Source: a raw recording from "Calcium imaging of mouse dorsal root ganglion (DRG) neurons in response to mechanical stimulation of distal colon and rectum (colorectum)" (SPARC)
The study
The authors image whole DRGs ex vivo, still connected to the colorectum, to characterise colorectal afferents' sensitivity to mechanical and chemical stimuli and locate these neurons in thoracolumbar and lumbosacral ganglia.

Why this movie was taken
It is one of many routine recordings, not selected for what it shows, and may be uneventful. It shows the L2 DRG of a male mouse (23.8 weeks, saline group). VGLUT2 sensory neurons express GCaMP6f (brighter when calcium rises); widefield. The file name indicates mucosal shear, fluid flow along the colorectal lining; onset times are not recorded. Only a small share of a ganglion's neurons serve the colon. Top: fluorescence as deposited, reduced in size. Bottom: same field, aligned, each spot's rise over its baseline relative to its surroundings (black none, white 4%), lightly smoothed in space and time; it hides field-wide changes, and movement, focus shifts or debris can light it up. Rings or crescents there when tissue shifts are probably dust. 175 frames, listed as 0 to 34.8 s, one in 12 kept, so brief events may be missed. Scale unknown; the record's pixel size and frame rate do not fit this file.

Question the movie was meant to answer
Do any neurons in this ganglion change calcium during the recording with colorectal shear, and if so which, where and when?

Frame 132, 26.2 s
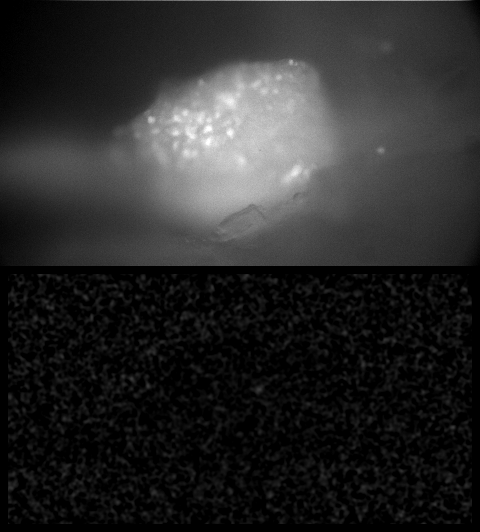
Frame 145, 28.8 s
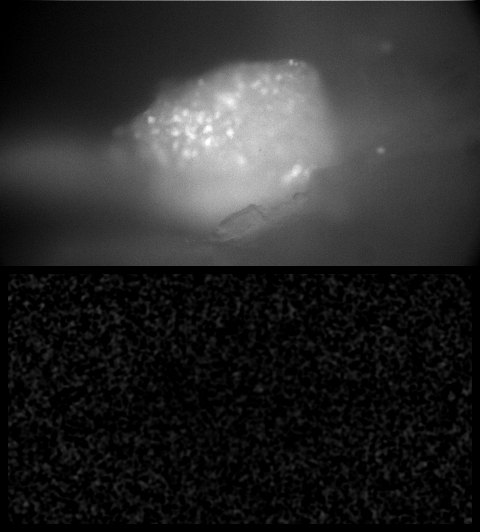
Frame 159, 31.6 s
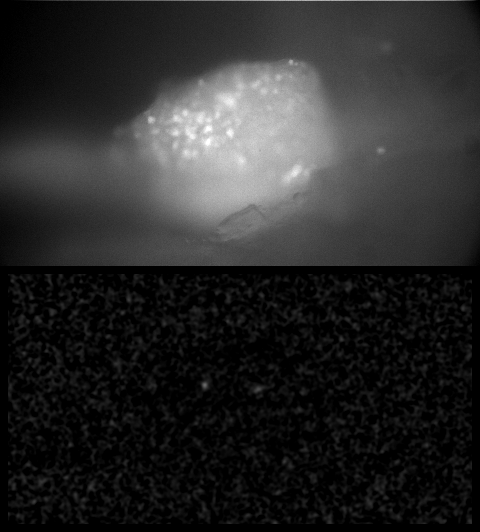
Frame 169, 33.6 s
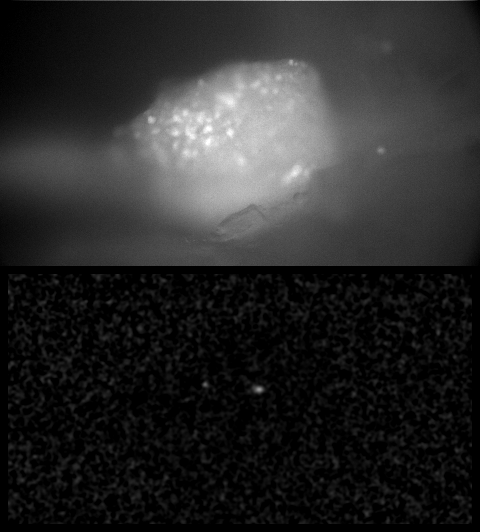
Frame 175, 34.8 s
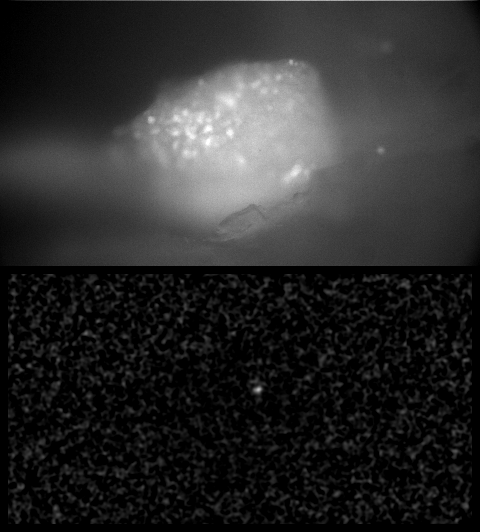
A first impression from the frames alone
A single mid-ganglion neuron ramps its calcium for over two seconds and is still rising when recording stops. Seen: a fixed compact spot is faint at 31.6-31.8 s, clear at 32.8 s, the strongest signal in the field at 33.6-33.8 s, and still bright at 34.8 s; the earlier notes put it at just over 1% at about 32.2 s, above 2% at 33.6 s and near 3% at the end. Nearly all other somata stay in the grain. Known: repeated spikes stack somatic calcium, while a single burst rises quickly and then decays. Inference: firing rate was probably increasing. Late shear onset, slow recruitment by epithelial mediators, spontaneous firing, and light- or injury-induced excitation all fit, because flow onset is not recorded. The last frames are less averaged, so the final amplitude is uncertain, though the climb at 33.6-33.8 s precedes the coarse grain.

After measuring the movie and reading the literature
One ganglion spot's calcium climbs late, cause untested
In one recording of a mouse ganglion taken during flow along the attached colon lining, one cell-sized spot brightened by about 0.7% at 25 s and by about 2.6% at the end, a real local change in one of four recordings of that ganglion, whose cause cannot be tested here.

What cannot be tested comes first. There is no flow log, no no-flow recording and no second shear trial in this focal plane, so whether colorectal shear caused this event is open. Nor are single spikes resolved, so firing is inferred.

What is seen is one event, in one cell-sized spot, in one movie. Sensory neurons' cell bodies brighten when calcium rises. Of all local maxima in this L2 ganglion, exactly one rises by more than 1% at the end: 2.30%, the next being 0.86%. It is in the deposited fluorescence, and its surroundings do not rise. At rest the spot is as bright as its surround, so a simulated half-pixel shift or a blur changes it by at most 0.22%. All its parts rise together. Smoothing in the derived panel therefore did not create it. Keeping one frame in 12 could, however, turn separate spikes into an apparently smooth climb.

The first reader's onset needs correcting. A step of about 0.7% at 25.0 s, then a ramp from about 31.6 s, fits better than one hinge, a curve or two hinges (BIC -398 against -335, -350 and -376). The first stage alone is smaller than the largest any-time excursion elsewhere (1.31%), so it is believed for its persistence at this spot. Whether the signal still climbs in the last 0.6 s is lost in noise. A second, motion-sensitive spot rises weakly at 29-34 s and falls back.

Several results count against a shear response. Late rises above 1% occur in both distension movies of this ganglion (2 and 1 spots) but in only one of its two shear movies. One of the distension rises is a focus-sensitive soma that drifts upward in both movies, so it may not be calcium. Tissue motion, mostly in the other movies, suggests flow from about 5 to 27 s (inference); the first step would then be 20 s late. Mucosal afferents are described as firing briefly and as rare in splanchnic nerves. For shear, the same place shows no end rise in same-plane distension, though it does show a marginal 0.30% at 24-28 s. The motion regression explained almost nothing (R2 0.02) and is not strong support.

The nearest paper, PMC7991386, documents spike summation raising baseline GCaMP6f above 0.5 Hz in this preparation. Only this single unclocked example is left as new. The best reading is an ordinary calcium rise, probably summed spikes, of unknown and perhaps spontaneous cause.

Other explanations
1. Spontaneous or injury-driven firing unrelated to flow, about 40%. For: late rises appear in 2 of 2 distension movies of this ganglion too, one event, no repeat. Against: no no-flow recording shows it directly.
2. Delayed shear-evoked firing, about 20%. For: no end rise at this place in same-plane distension, as a mucosal unit would give. Against: 0 late rises in the other shear movie (different plane, so other cells), inferred 20 s latency, mucosal afferents described as brief and 1-4% in mouse splanchnic recordings.
3. Post-flow response, about 8%. For: ramp follows inferred flow end near 27 s. Against: first stage begins at 25.0 s.
4. Non-spiking calcium, glial or light/damage-related rise, about 17%. For: slow rise to 3.3% in another soma under distension. Against: that soma is focus-sensitive and drifts upward in the main movie too, so it may be no calcium signal.
5. Motion, focus, dust, processing, about 10%. Against: raw trace, annulus, simulated shifts. For: motion regression is uninformative (R2 0.02).
The remainder is left unassigned.

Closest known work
PMC7991386 (opened), nearest: same preparation, indicator, stimuli; baseline GCaMP6f rises when stimulation exceeds 0.5 Hz. Differs: timed electrical drive. Left as new: only this one unclocked, two-stage late rise in one L2 spot.
PMC6513768 (opened): same method in L5-S1; gradual baseline increase above 0.5 Hz. Differs: segments, timed stimuli.
PMC6288476 (opened, review): mucosal afferents silent at rest, brief burst to stroking, rare in splanchnic nerves. Differs: electrophysiology, bears on cause.
PMC11017743 (opened, passages): in vivo spontaneous DRG calcium activity, 7.9% of neurons in saline-injected controls. Differs: GCaMP6s, L4, in vivo.
PMC3791392 (search abstract only, not opened): stretch-activated firing in colonic endings.

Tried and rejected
Rejected: tissue shift and blur (simulated), annulus or field brightening, saturation, single-hinge, quadratic and two-hinge time courses. Weak or inconclusive: nuisance regression (R2 0.02); stimulus timing from tissue motion; the L1 distension positive control, where several panel spots peak near 22-24 s and others later, so it shows the panel can reveal driven-looking activity but not its timing.
Processing: the panel's smoothing and end-of-file averaging cannot have produced the rise, since it is in the top-panel frames. Spatial reduction and 8-bit display can alter amplitude. Keeping 1 frame in 12 without averaging could hide or alias separate spikes into a ramp, so smoothness is not established; it could not make one spot rise alone for ten seconds.

